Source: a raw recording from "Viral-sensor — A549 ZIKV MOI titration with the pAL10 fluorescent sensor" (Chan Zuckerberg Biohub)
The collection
Live human A549 lung adenocarcinoma cells carrying a fluorescent Zika-virus sensor were filmed uninfected or with Zika virus at MOI 0.2, 1 or 5, with 16 fields from one well per condition. It belongs to a viral-sensor timelapse effort.

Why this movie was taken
It is one field of well 06, MOI 0.2, the lowest dose; nobody chose it for what it shows. Left: confocal fluorescence, white = pAL10. Right: label-free phase of the same field, one plane. From general knowledge, not the record, sensors of this kind are anchored in the endoplasmic reticulum and move into the nucleus once the viral protease cuts them. 100 frames, 30 min apart, cover 0 to 49.5 h after the first frame; time since infection is not recorded. Scale 0.412 µm per pixel. Fluorescence is a projection that may not span the cells' whole depth, shown at fixed contrast with gamma 0.7; the brightest parts can saturate. Bleaching, drift and focus are uncorrected. Fields of one well can overlap, so they are not independent replicates.

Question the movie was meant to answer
Does the sensor's brightness or location within cells change over time at this dose, in which cells and when, and do the cells' shape, number or phase appearance change?

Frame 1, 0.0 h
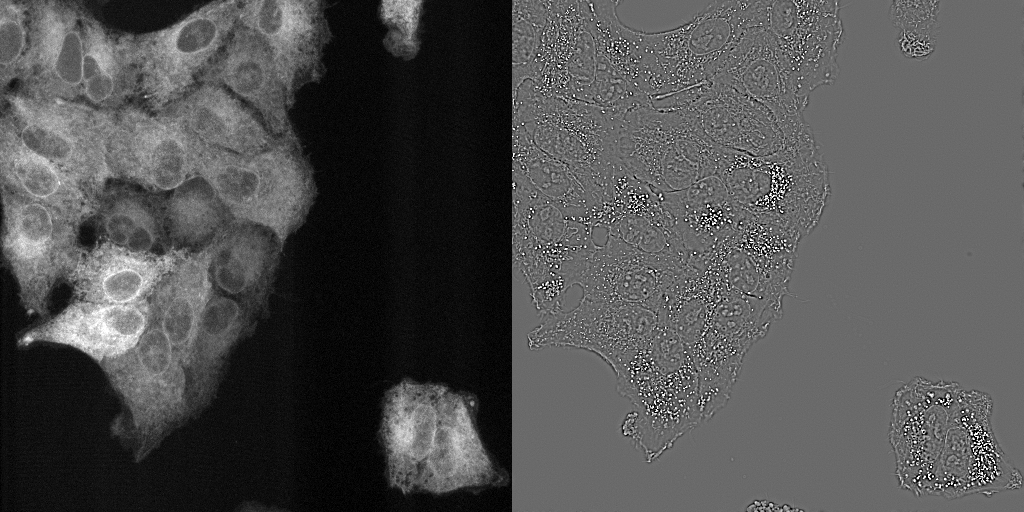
These A549 cells, an alveolar-type lung adenocarcinoma line, grow as a cohesive epithelial island with free, ruffled margins, plus a few cells separated from it by bare substrate. Each carries pAL10, which by general knowledge of such sensors is tethered to the endoplasmic reticulum. Zika virus translates its polyprotein on that membrane and cuts it with the NS2B-NS3 protease; the same cut should free the reporter to enter the nucleus. The experiment therefore asks which cells build up active protease, and when. At MOI 0.2, if the nominal dose holds, roughly one cell in five would be infected at first, with neighbours following as progeny virus spreads.

For now the sensor looks uncut: pAL10 fills a mesh-like cytoplasm and outlines the nuclear envelope, which is continuous with the ER, while nuclei stay darker than their surroundings. Their faint interior signal is probably ER above or below them caught in the projection, though a little free reporter is possible. Two adjacent cells at the island's lower left are much brighter, yet their nuclei are also rimmed and darker, so this probably reflects expression level rather than infection. In phase, cells are flat and spread, with nucleoli and clusters of refractile granules, perhaps lipid droplets or lamellar bodies. None is clearly rounding or dying, but uncut sensor cannot exclude early infection.

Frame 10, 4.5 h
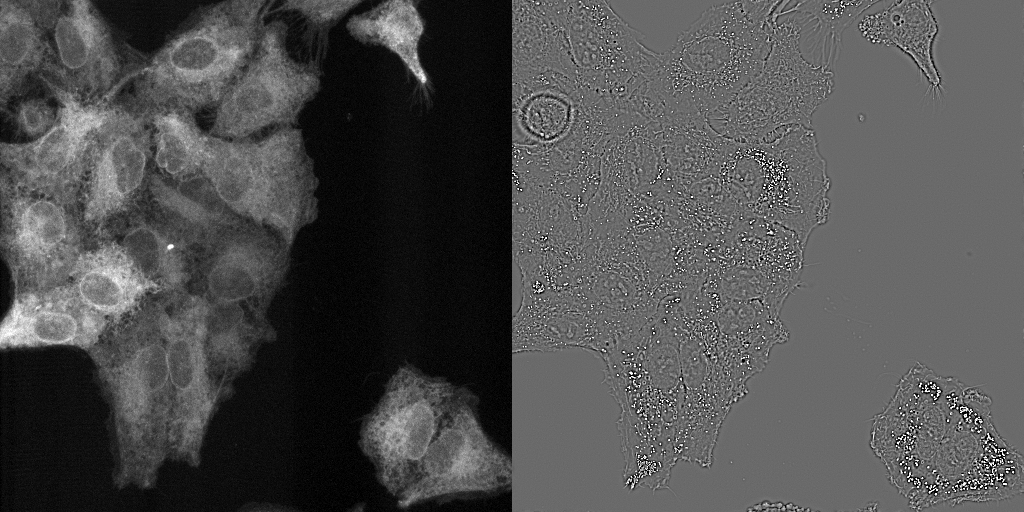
The island is still cycling and migrating, with no clear sign of protease activity. One interior cell rounds up by 1.5 h, its sensor-labelled membranes encircling an irregular dark core, probably condensed chromosomes that exclude ER. By 2.0 h two smaller cells occupy its place, and both flatten around rimmed nuclei, one markedly lobed, by 4.0 h. The brief brightening therefore reflects rounding during mitosis, which stacks ER into a thicker, more compact body, not sensor cleavage. A second cell near the island's upper left has rounded at 4.5 h, with a strong phase halo; it may be entering mitosis, though early death is possible.

Elsewhere, cells slide past one another, gaps open spanned by thin retraction fibres, and the isolated upper cell moves and changes shape. The two bright cells keep darker, rimmed nuclei, supporting high expression. The detached pair's nuclei nearly match their cytoplasm, as at the start, so they remain ambiguous. A compact bright speck between cells is probably a shed fragment or aggregate.

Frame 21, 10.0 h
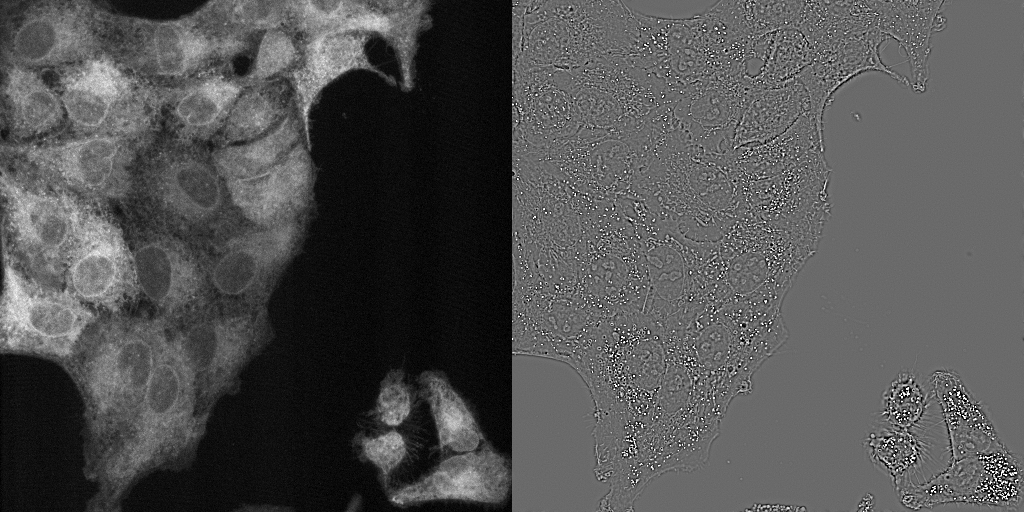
Proliferation dominates this interval, with no clear sensor cleavage. A spread cell at the island's free edge rounds by 6.5 h, leaving retraction fibres across its old footprint; these adhesive tethers probably guide respreading. Two daughters are present by 7.0 h and have flattened back to the margin by 8.0 h. The cell above them contracts and probably divides too. In the detached pair, one cell has divided by 5.5 h and the other by 10.0 h, leaving four cells. The upper-left cell that rounded earlier has lost its halo by 5.5 h, favouring mitosis over death.

The isolated upper cell joins the island by 10.0 h, its concave edge suggesting contractile tension between adhesions.

The new edge daughters' nuclei are hard to tell from their cytoplasm. Because they have just divided, thicker ER overlying the nucleus is the simpler explanation, though some free reporter remains possible. The bright cells keep rimmed, darker nuclei. Continued division does not rule out early infection.

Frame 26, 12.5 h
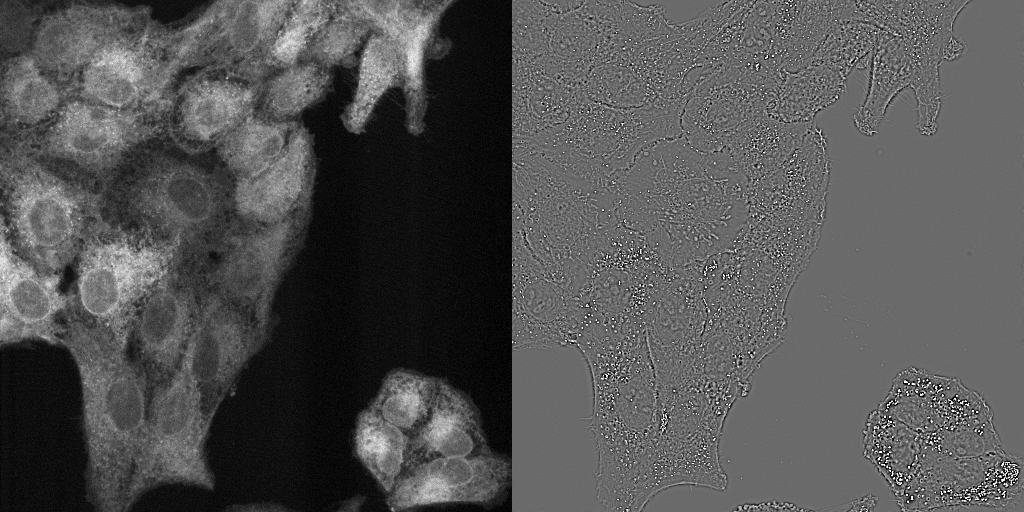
The cells are respreading after division and remodelling their adhesions, with no convincing sensor cleavage. In the detached colony, the newest daughters reattach within about an hour, and by 12.5 h all four cells have closed the central gap, probably sealed by cell-cell adhesion. Dense ER now lies to one side of each rimmed nucleus. That arrangement weakens the case for free reporter here, although the nuclei still match the thinner cytoplasm.

The cell at the upper notch releases its rear tether by 11.0 h, extends a long process by 11.5 h, then shortens it as a second, broad arm forms, suggesting repeated testing of the bare substrate. The two lower island cells elongate, and their shared edge becomes concave, probably under tension between corner adhesions.

The edge daughters' nuclear rims are intermittently clearer, favouring overlying ER. Just below them, an edge cell's previously darker nucleus becomes indistinct at 12.5 h; overlying ER or focus is likelier than reporter entry, since its signal has not clearly risen. The bright cells keep dark nuclei.

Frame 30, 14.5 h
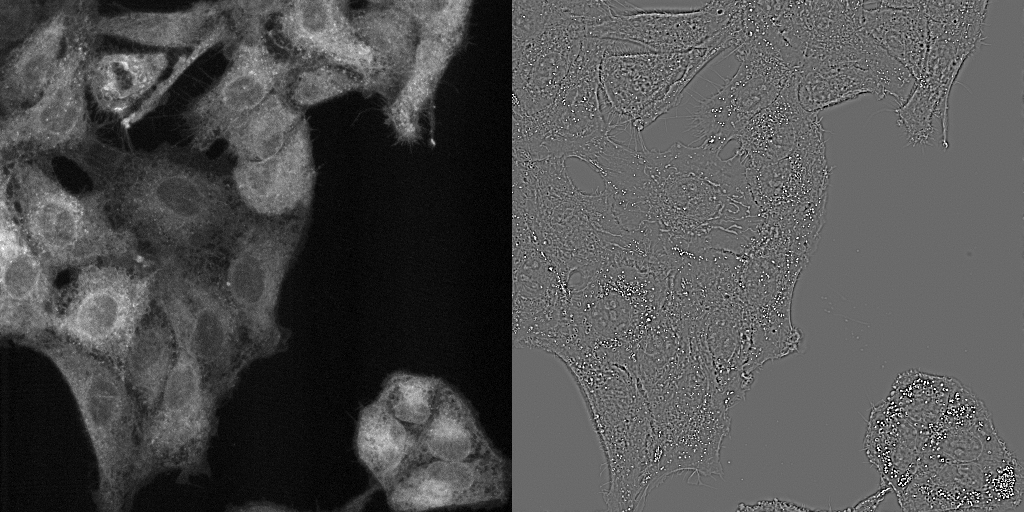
The island is losing cohesion locally while its cells keep cycling, with no convincing sensor cleavage. Between two upper-island cells a slit opens by 13.5 h and widens into bare substrate by 14.5 h, crossed by thin fibres. Contractile pull probably outstrips adhesion there, and fibres remain as the membranes retract; infection is not needed to explain this. Bordering the gap, a cell with an ordinary rimmed nucleus at 14.0 h becomes compact and brighter within 30 min. Its sensor-labelled membranes now surround an irregular dark core, probably condensed chromosomes after envelope breakdown, although early death is possible until it divides.

The notch cell's two arms give way to one long process, and the lower edge cells part and withdraw, breaking their shared concave margin.

The right-edge nucleus that was indistinct at 12.5 h is clearly dark again, supporting overlying ER or focus. The bright cells' cytoplasm dims toward their nuclear level; without a clear nuclear rise, thinning, bleaching or focus is likelier than cleavage.

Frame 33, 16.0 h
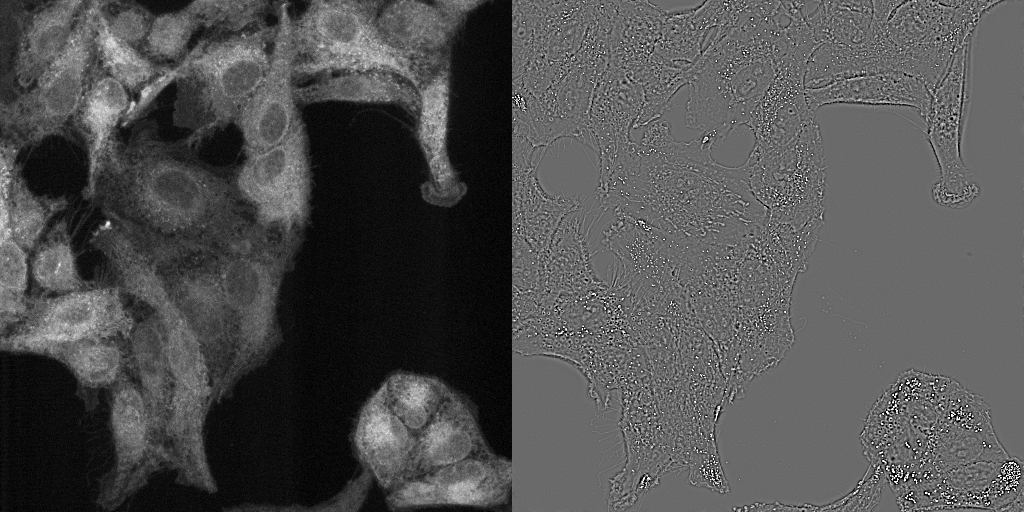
Several A549 cells divide almost together here, and no sensor cleavage is convincing. The compact cell beside the slit becomes two rounded daughters by 15.0 h, so its dark core marked mitosis, not death. The elongated cell above it rounds and divides by 15.5 h, as does one at the lower-left margin. A fourth, in the left interior, forms a dark core at 15.5 h; two smaller cells there at 16.0 h probably are its daughters. Rounding withdraws ER-filled cytoplasm and exposes substrate crossed by retraction fibres, so these new gaps need not mean infection.

Beside the slit, one daughter grows a tapered tail by 15.5 h, while bordering cells push thin lamellae into the gap, partly refilling it.

The two right-edge daughters now have clearly rimmed, darker nuclei, strengthening the overlying-ER explanation. The lower bright cell elongates and its nucleus becomes hard to distinguish; without a clear nuclear rise, shape or focus is likelier than reporter entry.

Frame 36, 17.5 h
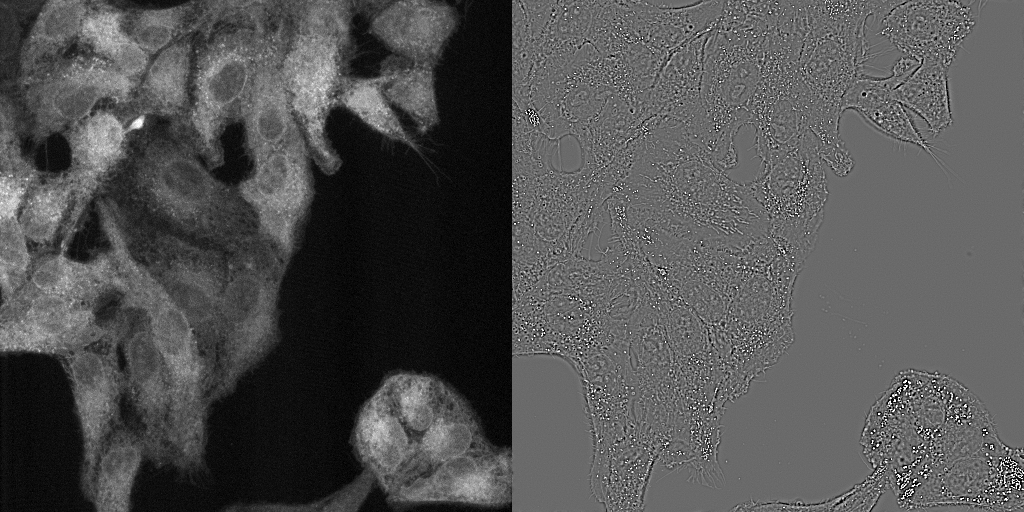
The free edge is reorganizing through rapid protrusion and retraction, and one edge cell's sensor is becoming ambiguous. By 16.5 h the notch cell has withdrawn its long process into a compact body while spreading a thin sideways lamella. That lamella is gone by 17.0 h, and by 17.5 h the cell is elongated again, trailing fibres still fixed to the substrate. Actin-driven spreading is probably alternating with actomyosin contraction as new adhesions fail to hold. Its neighbour, which spanned the notch with a concave edge, thins at its inner attachment by 16.5 h and recoils into a triangle by 17.0 h. A brighter cell advances into the vacated space, its ruffled lobe reaching past the upper edge daughter by 17.5 h. Another cell pushes into the slit, and post-mitotic cells at left respread.

The notch cell and the advancing cell lack clear nuclear outlines. In the notch cell the brightest pAL10 has become a smooth, unrimmed oval by 17.5 h, where a darker nucleus would be expected. Early reporter entry is possible, but compaction could also thicken the ER there. The edge daughters keep rimmed, darker nuclei.

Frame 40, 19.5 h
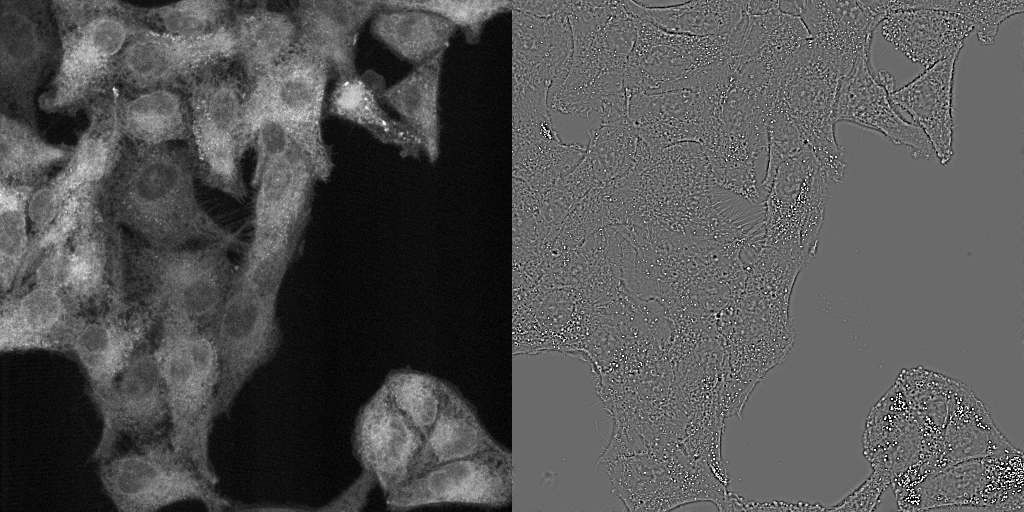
The notch cell now shows the sensor response this experiment was built to find, so it is probably infected. By 18.0 h, its long process withdrawn, its pAL10 forms a smooth, round pool about 15 µm across, nucleus-sized and without a darker interior, while granular ER signal still surrounds it. By 19.5 h the pool is smaller and brighter, and a thin lamella carrying scattered puncta spreads from the dimming cell. Reporter cut from the ER and collected in the nucleus explains both changes. Cells in other infected fields of this experiment follow the same course for hours, whereas two uninfected fields show none. With a similar sensor in U2OS cells, dengue virus drove reporter into the nucleus from about 8 h after infection (PMC9640912). The absence of a strong phase halo argues against mitotic rounding. Viral protein is unlabelled, so infection remains an inference.

Elsewhere the island keeps exchanging neighbours. In the left interior, a slender process withdraws by 18.5 h and the gap beside it closes by 19.0 h, while the gap farther up widens. The large, weakly expressing cell contracts away from the right-edge daughters by 19.5 h, leaving parallel retraction fibres still anchored across the bare substrate. Its nucleus remains rimmed and darker, as do most others, so cleavage is confined to one cell.

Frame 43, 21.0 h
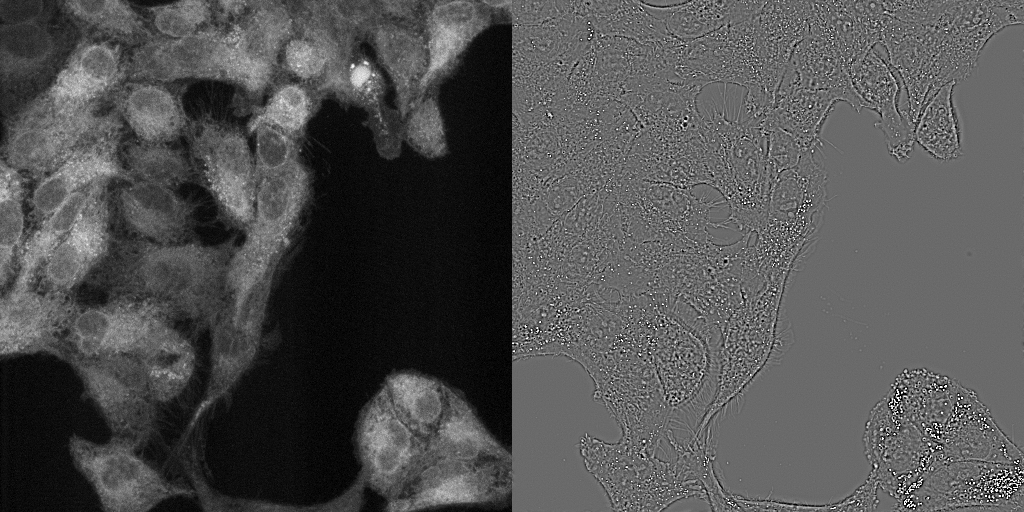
Several A549 cells divide in quick succession, while sensor cleavage is evident only in the notch cell. The large, weakly expressing cell rounds around a dark core by 20.0 h, leaving retraction fibres across its old footprint. Two daughters lie there by 20.5 h and respread with darker nuclei by 21.0 h. Its contraction at 19.5 h was therefore probably the start of mitotic rounding, not just neighbour exchange. A brighter cell atop the edge column rounds similarly by 20.0 h; two small, bright cells by 21.0 h are probably its daughters. A lower-island cell has just contracted around an irregular dark core, probably entering mitosis.

The notch cell differs: it does not divide, and three hours after the bright pool became clear its cytoplasm has lost most pAL10 except puncta. What remains is a sharp, smooth oval, as expected if protease-released reporter is held in the nucleus. The oval is only about 7 to 8 µm across, smaller than neighbouring nuclei. The nucleus may be condensing, perhaps early in dying, or part of it may lie outside the imaged depth.

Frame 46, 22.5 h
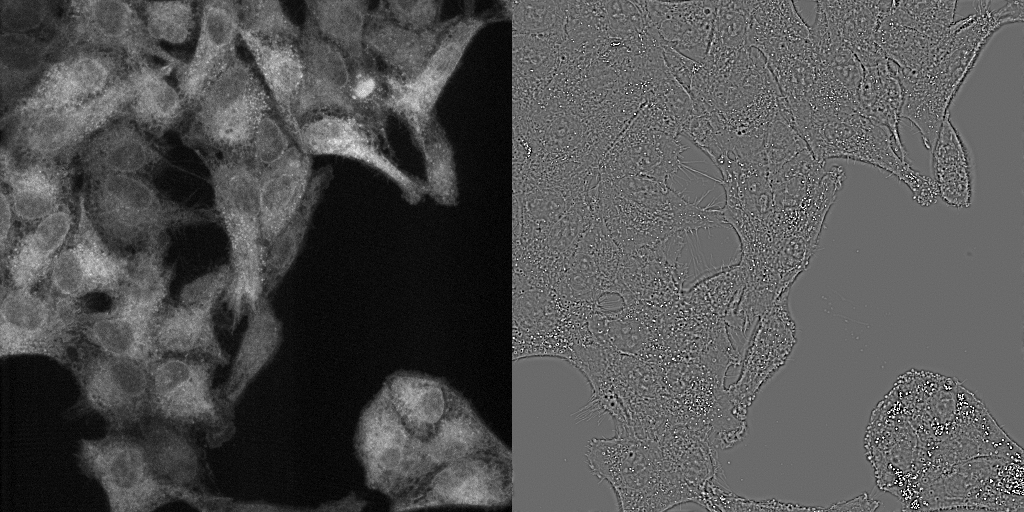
The island keeps proliferating and remodelling its edge, with sensor cleavage still confined to the notch cell. The lower-island cell with the dark core gives way to two rounded cells by 21.5 h, confirming mitosis. The lowest right-edge cell pulls in its long tail and rounds with a phase halo at 21.5 h; two spindle-shaped cells by 22.0 h are probably its daughters. The broad, dim central cell contracts around a dark slit at 22.0 h, probably also mitosis, which widens the gap beside it. Meanwhile, cells advancing from above refill the upper slit.

One of the bright post-mitotic cells atop the edge column migrates outward and stretches across the notch, forming a concave margin under probable contractile tension. A small neighbour detaches and looks beaded in phase at 21.5 h, but elongates and regains contact by 22.5 h, arguing against death.

The notch cell extends a thin, punctate arm at 21.5 h and withdraws it by 22.0 h, so it can still move although its cytoplasm is nearly empty of reporter. Its bright nuclear oval persists but is smaller and irregular, probably through condensation or partial loss from the imaged depth. Nuclei elsewhere remain mostly rimmed and no brighter than cytoplasm.

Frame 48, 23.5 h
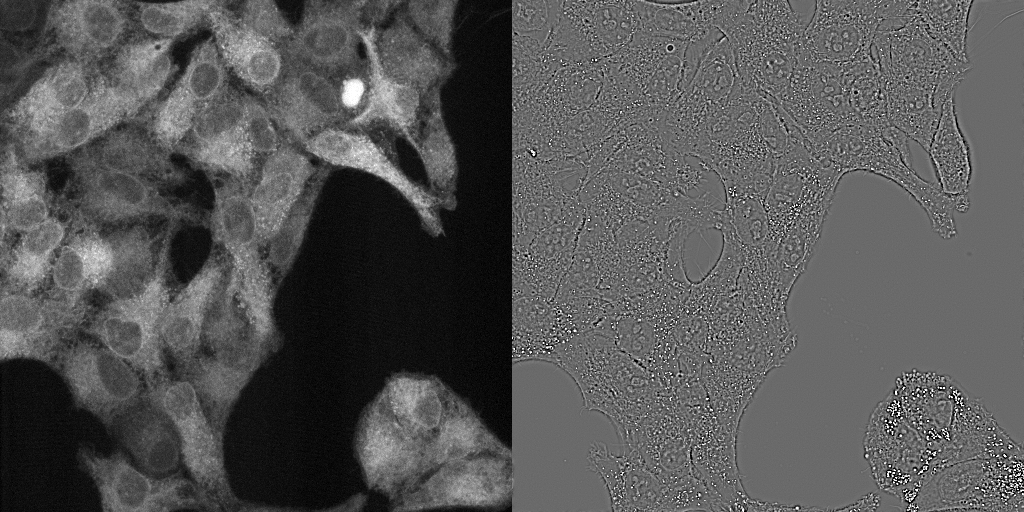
The notch cell keeps a reporter-filled nucleus while the cells around it spread. Its bright oval is larger at 23.0 h and by 23.5 h is smooth, sharply bounded and saturated, still set in dim, depleted cytoplasm. The apparent enlargement may be partly focus and saturation, so it need not mean a surge of new cleavage; the lasting separation of bright nucleus from emptied cytoplasm is the stronger evidence. A darker, rimmed nucleus lies right beside it, but that nucleus belongs to a neighbouring dim cell, and neighbours are pressing in on both sides. The oval remains smaller than those nuclei, consistent with condensation in a stressed or dying cell. Other nuclei stay dark with clear rims, so protease activity is detectable in this one cell only.

The island is resealing. The two spindle-shaped cells at the lower right edge spread and close the slits between them by 23.0 h, and a lower-island cell elongates, probably pulling the margin into a smooth concave arc. Bordering cells also narrow the central gap to an oval hole.

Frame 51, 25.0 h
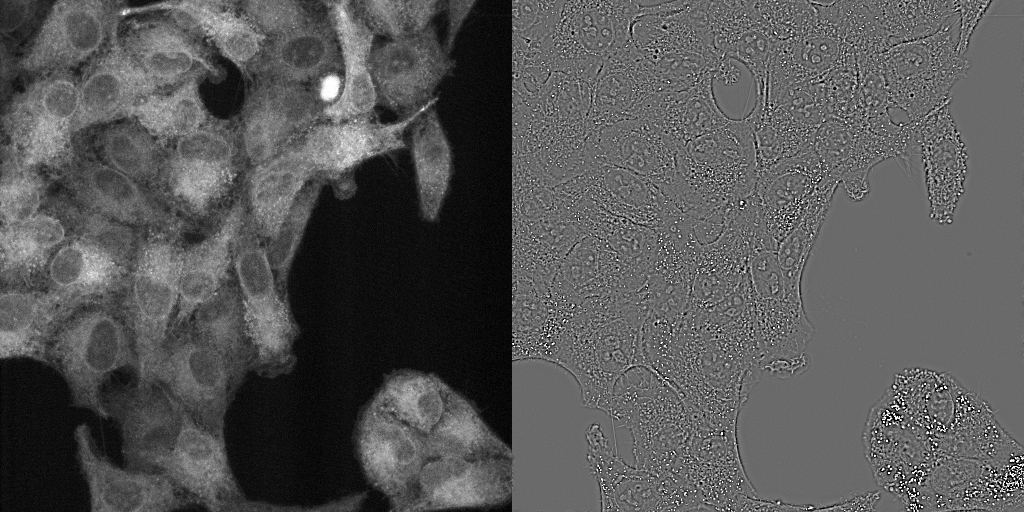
The notch cell is being squeezed between neighbours but keeps its reporter-filled nucleus. The bright oval looks smaller at 24.0 h and larger again at 25.0 h; this back-and-forth change is probably mostly focus and saturation, and it never regains an ER pattern or a darker interior. The bright cell on one side shows its own rimmed nucleus by 25.0 h, and the dim cell on the other side has one too. The oval therefore belongs to a third cell between them, whose depleted cytoplasm is the thin dark margin around it. Seven hours after the pool became clear, this persistence argues against a passing clump of ER. Its small size suggests a condensed nucleus.

The island keeps exchanging adhesions. The cell stretched over the notch releases its long arm by 24.5 h, leaving fibres, then extends a thinner process outward and a rounded lobe below by 25.0 h; its former partner remains a separate spindle. Bordering cells close the central gap, while an upper slit opens from 24.0 h into a wide hole, probably as local traction exceeds adhesion. Other nuclei remain mostly rimmed and no brighter than the cytoplasm, so widespread cleavage is still not evident.

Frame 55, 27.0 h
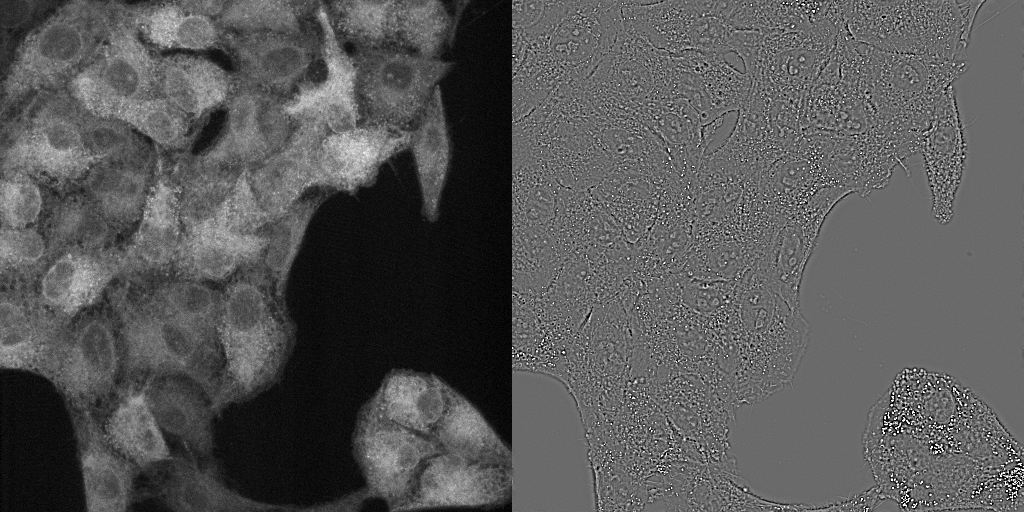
The cell with the cleaved sensor is lost from the island, probably by death. At 25.5 h its bright nucleus looks small again, and by 26.0 h it lies, irregular, at the edge of a dark, rounded body about 10 µm across. That body holds a few faint puncta, as the notch cell's depleted cytoplasm did, so it is probably the shrunken cell itself. By 26.5 h the bright nucleus is gone and only a crescent of neighbouring cytoplasm edges the dark body. In another field of this well, a cell with a similarly filled nucleus loses that signal within about an hour as it blebs and breaks up. Leakage of free reporter from a dying cell would therefore fit here, about eight hours after the response became clear. No blebbing is visible in phase, so extrusion or engulfment by the neighbour remains possible. By 27.0 h the body is smaller and that neighbour has spread a broad arm beside it.

Around it the island reseals. A cell carrying two dark vacuole-like spots pushes into the upper hole, narrowing it to a slit by 27.0 h, while lower-left cells close their gap by 25.5 h. The lower right-edge cell spreads a broad lamella, and the cell above the margin becomes compact and bright, probably through thickening. Several central nuclei are less distinct, but none clearly becomes brighter than its cytoplasm, so crowding or focus explains them better than cleavage.

